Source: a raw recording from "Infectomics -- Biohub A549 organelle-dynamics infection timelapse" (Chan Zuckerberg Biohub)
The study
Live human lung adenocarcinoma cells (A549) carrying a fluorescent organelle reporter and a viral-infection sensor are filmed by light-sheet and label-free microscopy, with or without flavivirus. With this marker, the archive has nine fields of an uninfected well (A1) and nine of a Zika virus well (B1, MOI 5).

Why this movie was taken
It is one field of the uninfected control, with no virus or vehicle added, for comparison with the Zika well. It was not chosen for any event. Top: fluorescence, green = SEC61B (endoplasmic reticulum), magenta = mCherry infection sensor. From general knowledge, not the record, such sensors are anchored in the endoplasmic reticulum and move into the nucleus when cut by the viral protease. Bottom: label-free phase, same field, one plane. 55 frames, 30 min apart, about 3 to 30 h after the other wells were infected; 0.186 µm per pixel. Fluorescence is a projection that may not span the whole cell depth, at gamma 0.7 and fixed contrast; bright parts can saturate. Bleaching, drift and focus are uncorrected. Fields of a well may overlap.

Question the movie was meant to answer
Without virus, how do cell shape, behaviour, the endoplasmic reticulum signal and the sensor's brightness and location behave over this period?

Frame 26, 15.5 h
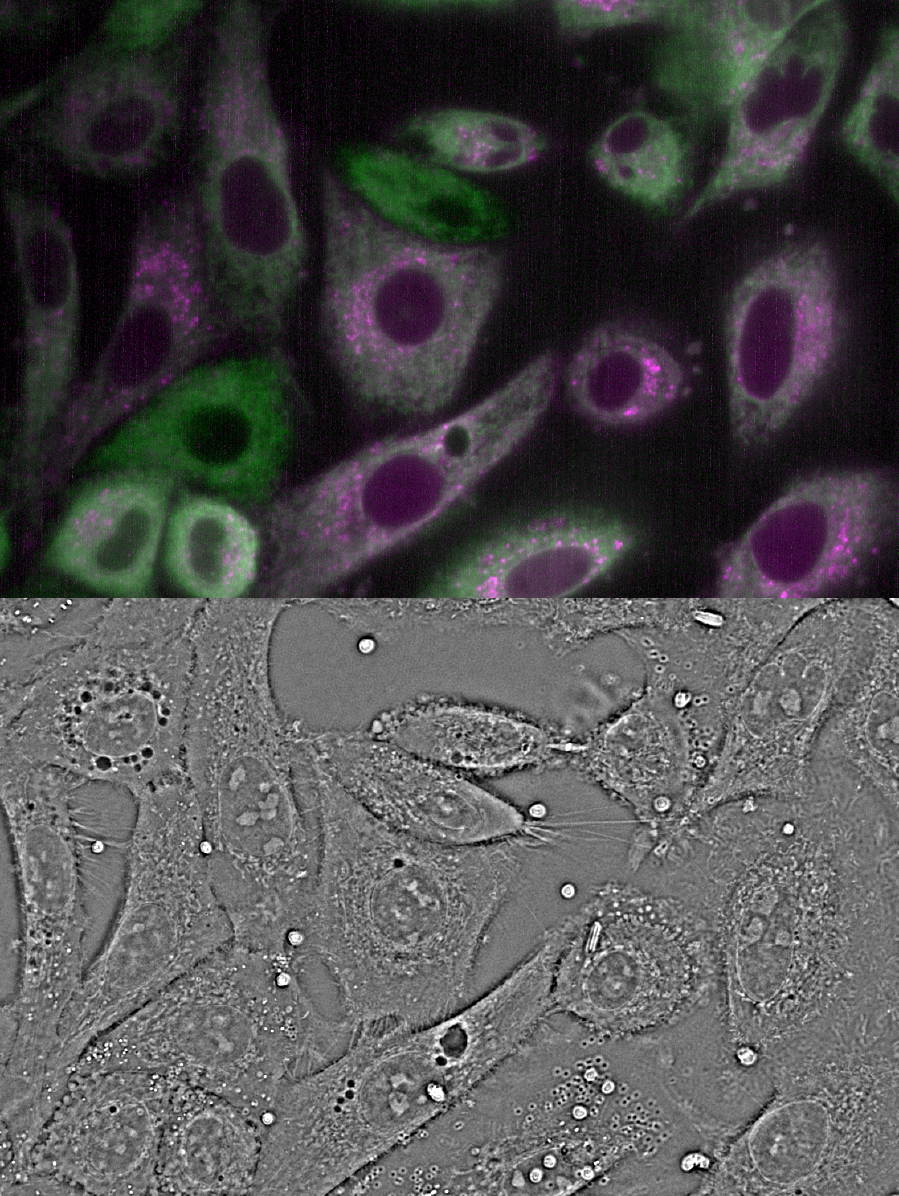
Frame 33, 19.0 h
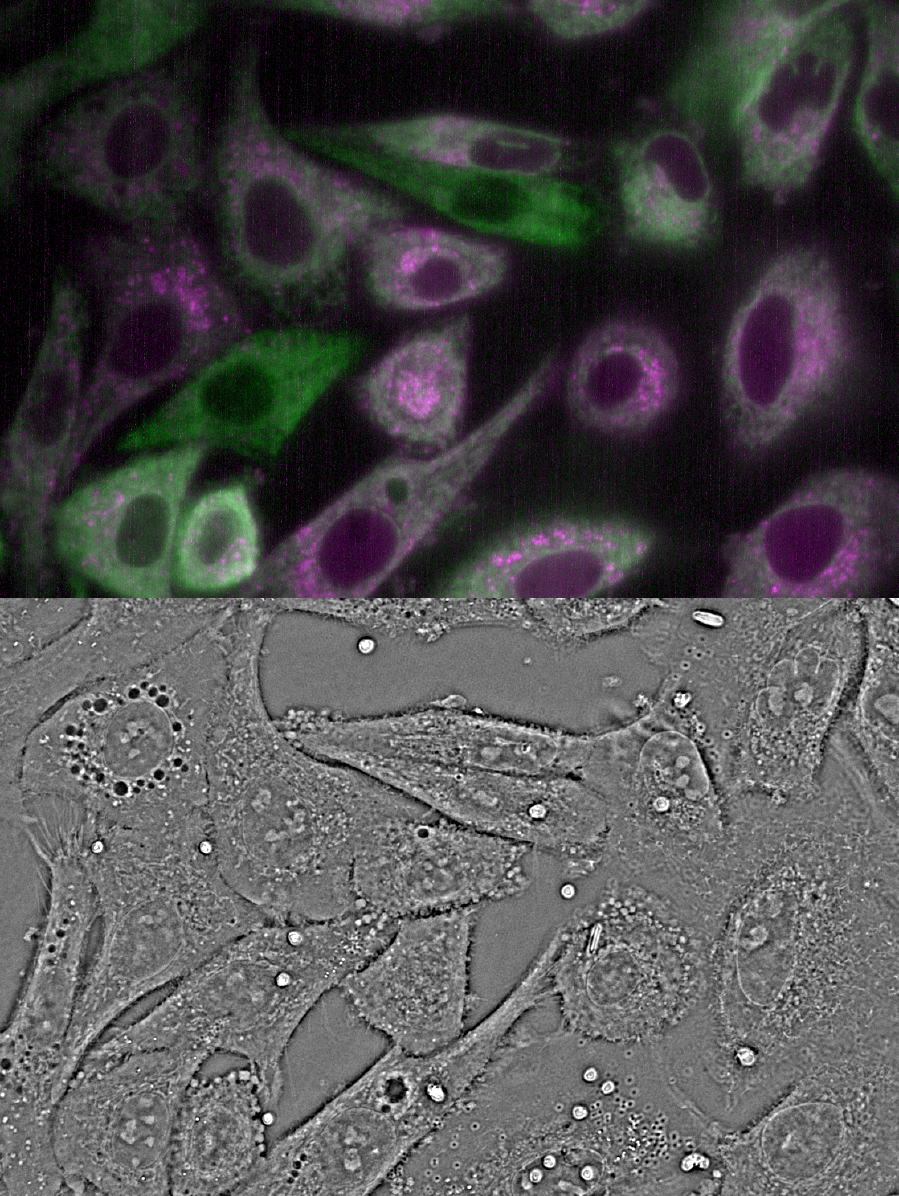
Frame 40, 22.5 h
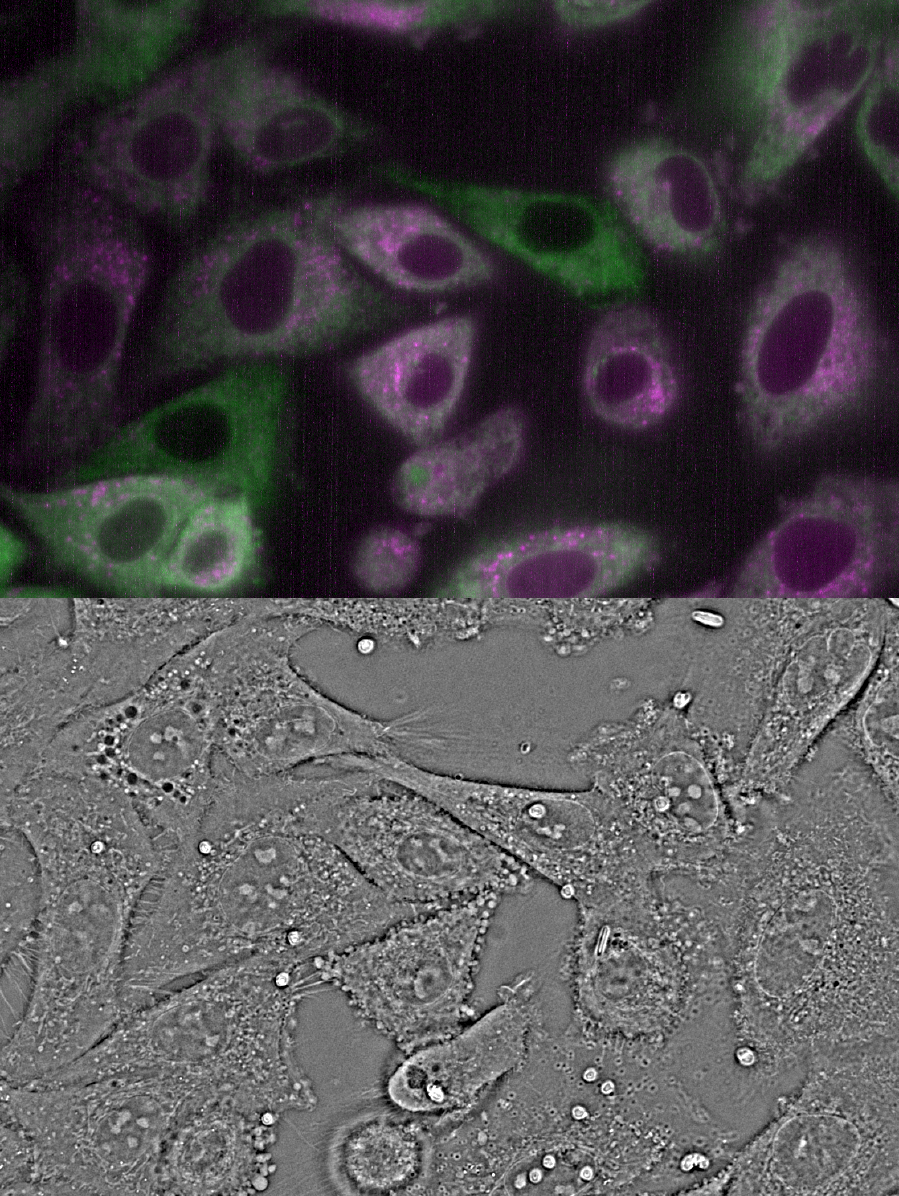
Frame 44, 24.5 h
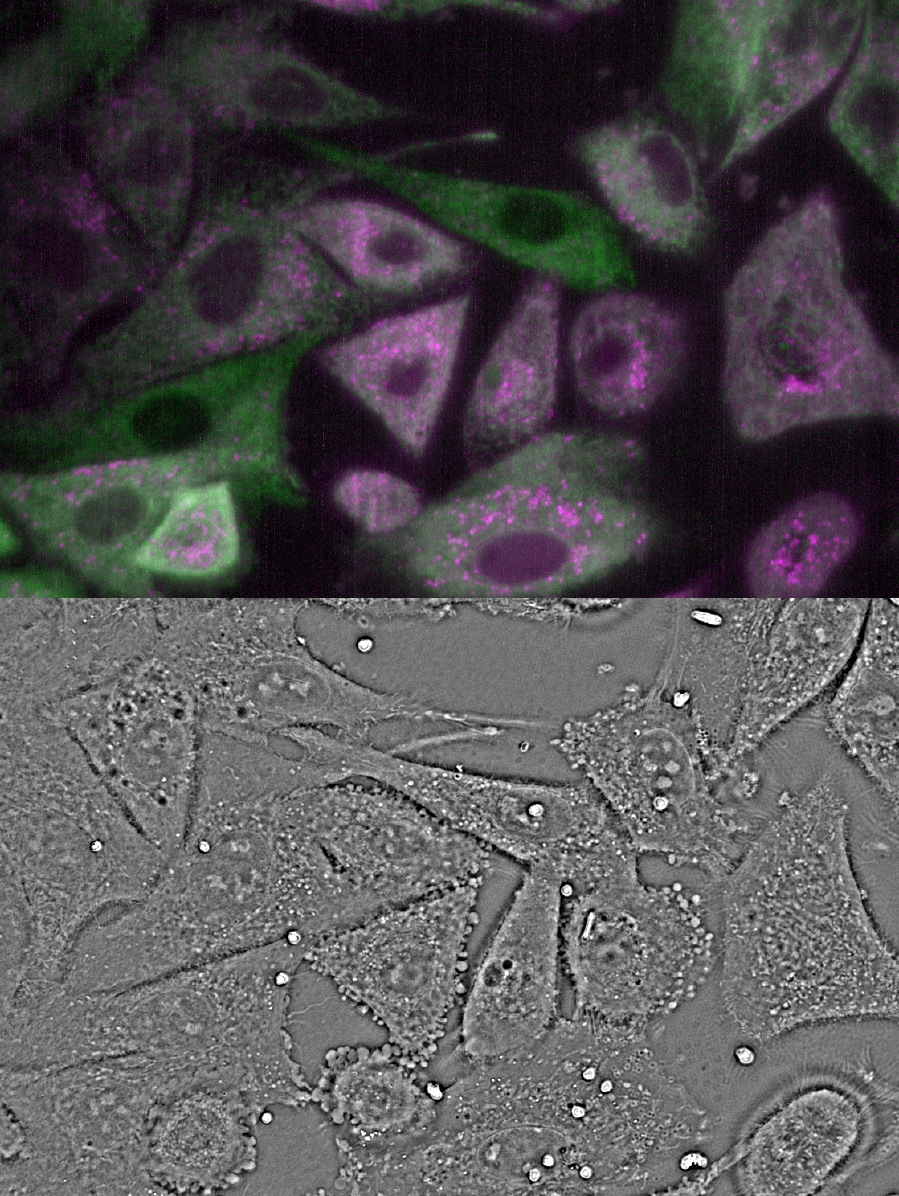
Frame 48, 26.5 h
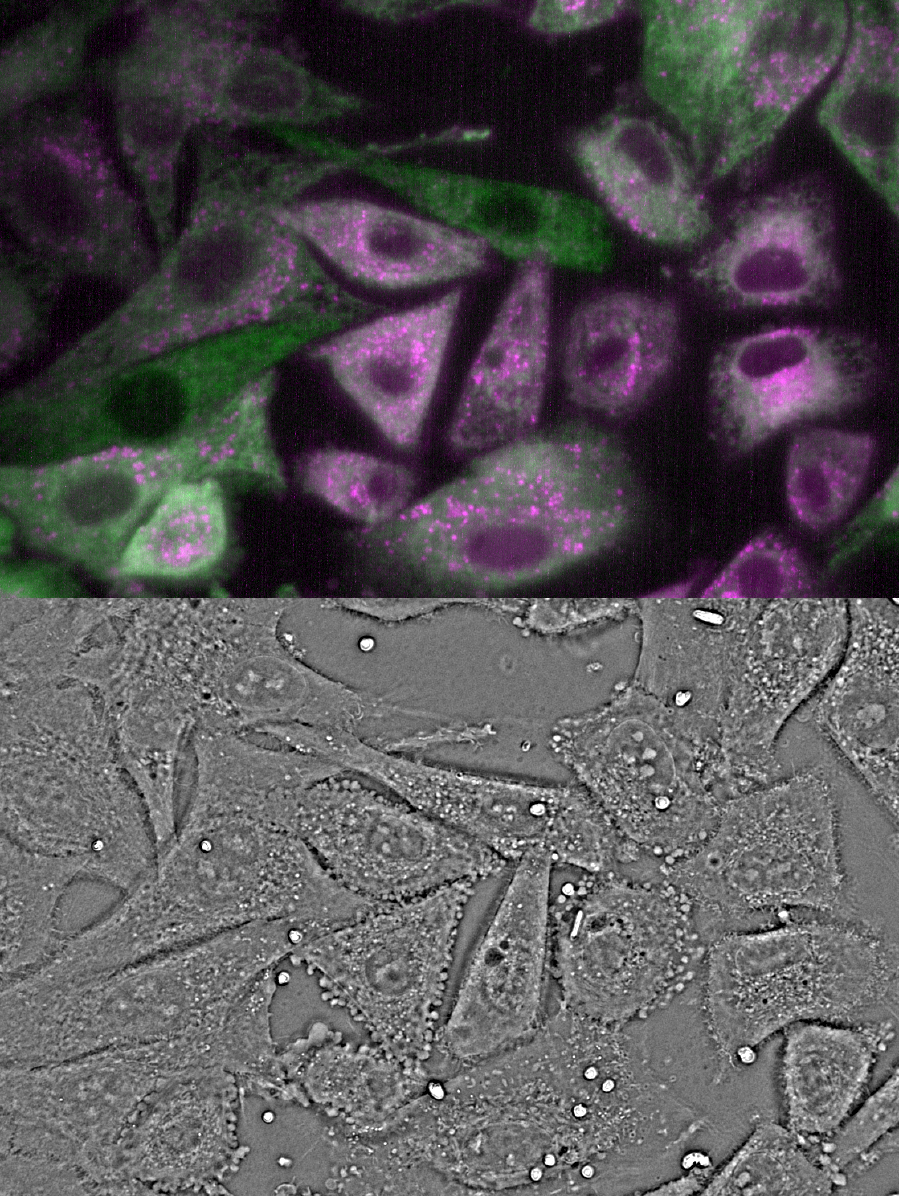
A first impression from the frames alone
A dark vacuole temporarily fills with green-channel signal but not sensor, keeps it through division, then clears. Seen: the vacuole is a dark hole until 19.0 h. It is brighter than the surrounding cytoplasm in the green channel, with no matching sensor, from 19.5-20.5 h to about 23.5 h. It fades by 24.5 h and is dark again by 25.0 h. Established: acidic, proteolytic lumens usually quench or destroy GFP-type reporters and spare mCherry, so ER engulfed together with sensor should look sensor-rich, the opposite of this. Inference: possible causes are a neutral-pH compartment holding SEC61B reporter without sensor, an ER sheet wrapped over the vacuole, or autofluorescent contents. The switch on and off suggests a change in the lumen, not simple dilution.

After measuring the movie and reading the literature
Vacuole gains green but not red, then clears
In one uninfected lung cancer cell, a bubble-like vacuole that had been dark in both colours for hours came to look filled with the green signal but much less with the red one, stayed so while the cell divided, and then faded back over about three hours.

This is one vacuole in one uninfected cell, and the tests that would name its contents (z-stack, reporter-free cells, pH or lysosome marker) cannot be run on these projections.

The vacuole, 3-4 µm wide, formed among phase-dark droplets at about 7-8.5 h. At 12-17 h it is a hole in both colours: relative to nearby cytoplasm, green 0.32 and sensor 0.30. That match is a built-in control for depth and registration.

The channels then part. At 19.0 h green is 0.50 against 0.34 for sensor; 19.5 h is out of focus. At 20-21 h green is 0.73-0.87, about level with cytoplasm, over a persisting sensor hole. As the cell rounds and divides (21.5-23.5 h) green reaches 1.09-1.55, with sensor at 0.54-0.83. One daughter inherits the vacuole. Green falls to 0.72 at 25.0 h and 0.38 at 30 h, level with sensor again. The observation holds with two corrections: the vacuole exceeds cytoplasm only from about 21.5 h, and clearing is gradual.

Against its own earlier frames, G/R is higher in 11 of 11 event frames in four of six measuring choices, and in 10 and 9 of 11 in the others. It exceeds random cytoplasm discs in 12 of 12 usable frames, although two frames before the obvious fill also pass that null narrowly. Part of the green rise is ordinary, since sensor also roughly doubles as the cell rounds; the excess is not.

The cause is inferred. A rimless disc fitting the vacuole through division, starting at least 2 h before rounding, favours contents over a covering ER sheet, about 65 to 30. The projection could turn such a sheet into an apparent fill. Lumen texture was no smoother than cytoplasm. Phase contrast changed only loosely with green and was equally low at 8-11.5 h without it. The satellite vacuole stayed green-poor but was not a red hole, so it is a weak control.

The colours are the reverse of usual ER delivery to lysosomes, where green is quenched and red persists. Reporter in a non-acidic lumen without sensor would fit; so would autofluorescent contents.

It was found in 0 of 4 other movies, with a scan of low recall; candidates viewed were edges, debris or texture. No paper accompanies the record. The nearest print result opened is ER markers entering pathogen vacuoles on fixation, undetected in live cells. I found no report of a reversible green-over-red fill, after a limited search. This is a well-measured single case of unresolved cause.

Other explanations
1. ER sheet or whorl over or around the vacuole, rich in SEC61B and poor in sensor: about 30%. For: a projection cannot separate cap from fill; the sensor is partly nuclear or soluble here and need not follow ER sheets; ER is rearranged in mitosis. Against: match to the vacuole outline for 11 frames, beginning 2-2.5 h before rounding.
2. Autofluorescent contents: about 25% (counted within lumen fill). For: green without red needs no ER uptake. Against: nothing explains its coming and going. Not testable here.
3. Loss of acidity unmasking quenched reporter: part of the 30%. Against: acid-stable mCherry should already have been visible unless the sensor never entered.
4. More cytoplasm above and below as the cell rounds: accounts for the red rise and an equal share of the green rise, not the excess. Below 5% as the whole cause.
5. Focus, drift, bleaching, saturation, registration: one frame only; below 3%.

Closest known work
Nearest opened: PMC4591358 (passages read). Sec61beta-GFP and ER-RFP appear inside Chlamydia (and similar structures in Coxiella) vacuoles during fixation but were not detected in live cells. Same: an ER marker inside a vacuole. Differs: pathogen, fixation artefact, both ER markers inside. Left as new, if the lumen reading holds: live, uninfected, green over red, reversible, through a division.
PMC6838186 (passages read): micro-ER-phagy delivers SEC62-labelled ER into endolysosomes. Same: ER material in a vacuolar lumen. Differs: recovery from ER stress, small endolysosomes, accumulation shown with bafilomycin.
PMC11864615 (passages read): on delivery of ER to lysosomes GFP is quenched and the acid-stable tag persists, the reverse colour pattern.
PMC9640912 (abstract opening only): related dengue protease ER reporter; nothing on vacuoles seen.
PMC11698090 (abstract opening only): lysosomal pH probe.

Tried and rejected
Misregistration: rejected, channels agree before and after. Bleaching or dilution: rejected, lumen green triples and then falls. Choice of disc and ring: rejected, six settings agree. Random variation: rejected by the same-vacuole and disc nulls. Smooth lumen as a sign of fluid fill: not supported, CV overlaps cytoplasm. Phase contrast as support: weak, and low at 8-11.5 h without green gain. Recurrence: candidates viewed were not vacuoles, but recall is low. Two last literature searches were refused, quota spent, so the literature check is limited.

